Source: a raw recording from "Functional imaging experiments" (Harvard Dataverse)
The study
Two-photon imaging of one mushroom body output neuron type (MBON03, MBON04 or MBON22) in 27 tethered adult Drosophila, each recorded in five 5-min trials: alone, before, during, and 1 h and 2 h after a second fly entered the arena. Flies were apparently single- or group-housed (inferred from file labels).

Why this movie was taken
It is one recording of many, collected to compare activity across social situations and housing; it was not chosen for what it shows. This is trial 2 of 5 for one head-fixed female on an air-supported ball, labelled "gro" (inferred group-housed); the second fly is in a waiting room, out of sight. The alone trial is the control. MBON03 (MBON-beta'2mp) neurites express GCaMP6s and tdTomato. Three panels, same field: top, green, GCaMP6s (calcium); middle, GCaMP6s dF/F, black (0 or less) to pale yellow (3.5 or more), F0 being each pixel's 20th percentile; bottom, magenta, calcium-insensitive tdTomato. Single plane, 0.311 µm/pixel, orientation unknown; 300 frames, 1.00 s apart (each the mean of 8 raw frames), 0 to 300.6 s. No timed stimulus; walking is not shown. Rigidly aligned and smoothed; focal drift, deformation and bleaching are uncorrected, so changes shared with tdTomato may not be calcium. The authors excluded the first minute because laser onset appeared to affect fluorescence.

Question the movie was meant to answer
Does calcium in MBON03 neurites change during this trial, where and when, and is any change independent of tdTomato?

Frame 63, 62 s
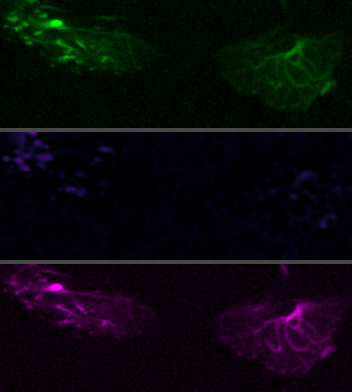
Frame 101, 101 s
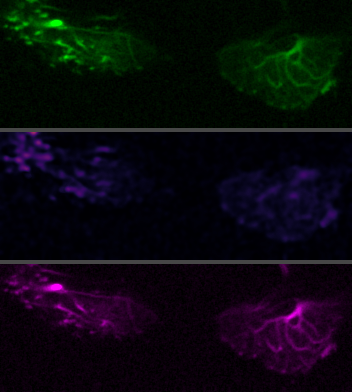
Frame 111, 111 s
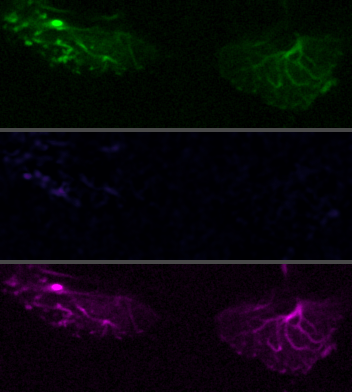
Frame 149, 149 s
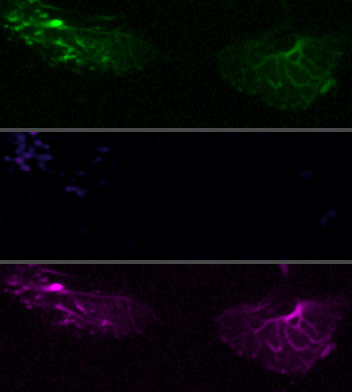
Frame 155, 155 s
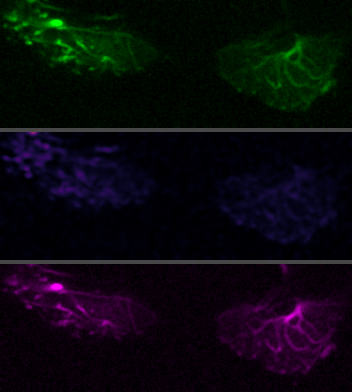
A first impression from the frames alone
Spontaneous diffuse calcium transients fill both arbors together, with no timed cue. Frames: in sections with nearly matching tdTomato, the mesh goes from dark to filled in both arbors (149 to 155 s, 171 to 180 s, 223 to 232 s) and empties again (180 to 184 s). The earlier analysis found the two tdTomato-normalised traces correlated at about 0.9 with zero lag after the first minute. Known: published maps show one MBON03 per hemisphere, with dendrites in beta'2. Inference: a bilateral drive, such as Kenyon cell, dopaminergic or behavioural-state input, may reach both cells. Each arbor might also contain processes of both cells, which would give synchrony without shared input. A whole-field optical artefact is less likely because tdTomato does not follow. The alone trial also has transients, so a second fly is not required.

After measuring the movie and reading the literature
Paired calcium rises in both MBON03 arbors
In one fly with no timed stimulus, calcium in the two branch fields of a mushroom body output neuron type, one on each side of the field of view, rises and falls together within about a second, in all five recordings, though the cause is untested.

MBON03 reads out the beta'2 compartment of the mushroom body, with one such cell per hemisphere and dendrites in the lobe opposite its cell body (PMC4273437). Do both arbors in this field brighten together, and why? The tests that would settle the cause, a walking trace, a single labelled cell, other flies and a calcium-insensitive green control, could not be run.

The synchrony is real. In the main trial the two GCaMP/tdTomato ratios correlate at about 0.9 with no lag at 1 s sampling, against a time-shifted maximum of 0.37. From 171 to 180 s the ratio rises 26% on one side and 38% on the other while tdTomato changes by 0 and 1%. In focus-matched frames the correlation stays at 0.90. Eleven of 12 right peaks have a left partner, well above chance.

The correlation appears in 5 of 5 trials of this one fly, including alone. After regressing out tdTomato structure it is smaller, 0.53-0.72, but still above every shifted null. Peak pairing is weaker elsewhere: clear in two of the four other trials, marginal when alone and at chance at 2 h.

Two corrections follow. Thick branches rise as much as the fine mesh, so this is a whole-arbor change. And unchanged tdTomato does not exclude a green-detector fault. The bouton zone does: it changes less than the rest of the same arbor in 5 of 5 trials, at matched brightness in the main one.

Averaging 8 raw frames hides lags below 1 s and smooths events, but cannot create correlation above a shift null that keeps the smoothing. Whole-field alignment and focus can share motion between sides, which is why the regressed values are the safer ones.

Shared input to both cells is my first choice (55%). Walking raises activity across brain regions and in dopamine neurons (PMC10168698, PMC6395010), most PAM dopamine neurons reach both lobes, and exciting them raises calcium in this MBON group (PMC4637407). The close rival (33%) is one signal seen twice: a thin labelled thread lies between the arbor tips in 5 of 5 trials. I first counted left-right mismatch against it, but tdTomato structure explains 27-61% of that mismatch, so that argument is weak. Published anatomy, with contralateral rather than bilateral dendrites, remains against it.

The nearest paper opened, PMC10168698, already reports brain-wide walking activity with mirrored components. What is left is a single-fly example in MBON03. No source paper was found, and the record does not mention it. The ratios should be tested against the deposited treadmill data in the other flies.

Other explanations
1. One signal seen twice: each arbor contains processes of both cells, or signals pass along crossing neurites, about 33% as main cause. For: a thin labelled thread lies between the two arbor tips in 5 of 5 trials (red z 13-31; in 2 of 5 the green peak is not at exactly the red row: 1 px off in main, 7 px off in 'during'); the driver is unknown and may include other MBONs; mismatch between sides is largely explained by focus. Against: Aso et al. describe MBON-beta'2mp dendrites as contralateral and list only three other types with bilateral dendrites; an ordinary crossing primary neurite or minor axon would give the thread; peak pairing is at chance at 2 h.
2. Focus, deformation or motion, about 5%. For: red itself correlates 0.76 between sides in the main movie, and structure components explain 31-37% of ratio variance there and 31-62% across trials. Against: residual r 0.53-0.72 in 5 of 5 trials; focus-matched r 0.90 in the main movie, 0.70-0.85 in the others.
3. Green detector gain or stray light, about 2%. The first reader's argument from tdTomato does not exclude this. Against: bouton zone follows with slope 0.57 (CI 0.47-0.66) against 0.89 for the rest of the left arbor, at every brightness, and below the rest of the left arbor in 5 of 5 trials (0.39-0.63 against 0.55-0.92).
4. Social cue, about 3%: the alone trial shows the correlation.
5. Other causes, about 2%, such as pH or haemolymph effects on GCaMP: not testable here.

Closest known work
Nearest: PMC10168698 (opened, passages). Same: spontaneous brain-wide activity increase with walk; some components mirrored in the two hemispheres. Differs: not MBON03 arbors; walking was measured there and not here.
PMC6395010 (opened, passages): dopamine-neuron activity tightly locked to walk. Differs: no MBON type isolated.
PMC4273437 (opened, passages): MBON-beta'2mp anatomy; contralateral dendrites, main axon on the dendrite side, minor axon on the other. Differs: no activity.
PMC4637407 (opened, passages): PAM stimulation raises calcium in gamma5/beta'2 MBONs. Differs: evoked, pooled MBON types.
PMC12889419 (preprint opened, passages; published form PMC13537232 not opened): larval modulatory neurons respond symmetrically to one-sided odour; MBONs vary. Differs: larva, odour-evoked.
PMC4416108 (opened, keyword search gave no match): MBON-beta'2mp odour responses.
Left as new: only that these two MBON03 arbors in one fly show correlated untimed calcium changes in five trials.

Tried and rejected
Rejected as the whole explanation: focus drift, uniform green gain, black-level clipping (no zero pixels in the mesh, no brightness dependence), repeated frames (no near-zero consecutive differences).
Rejected claims: a mesh-specific signal (thick branches follow); peak pairing in every trial (chance level at 2 h); mismatch as clean proof of two independent signals (27-61% explained by tdTomato structure).
Not run: walking correlation (no trace; behaviour movies are not frame-matched), other flies, single-cell labelling, GFP control.
Processing: frames are means of 8 raw frames, aligned and smoothed. Averaging hides lags under 1 s and lengthens autocorrelation, but shift nulls keep autocorrelation and are exceeded; per-pixel F0 in the dF/F panel was not used. Alignment is on tdTomato for the whole field, so it could share motion between sides, which the structure regression addresses only partly.

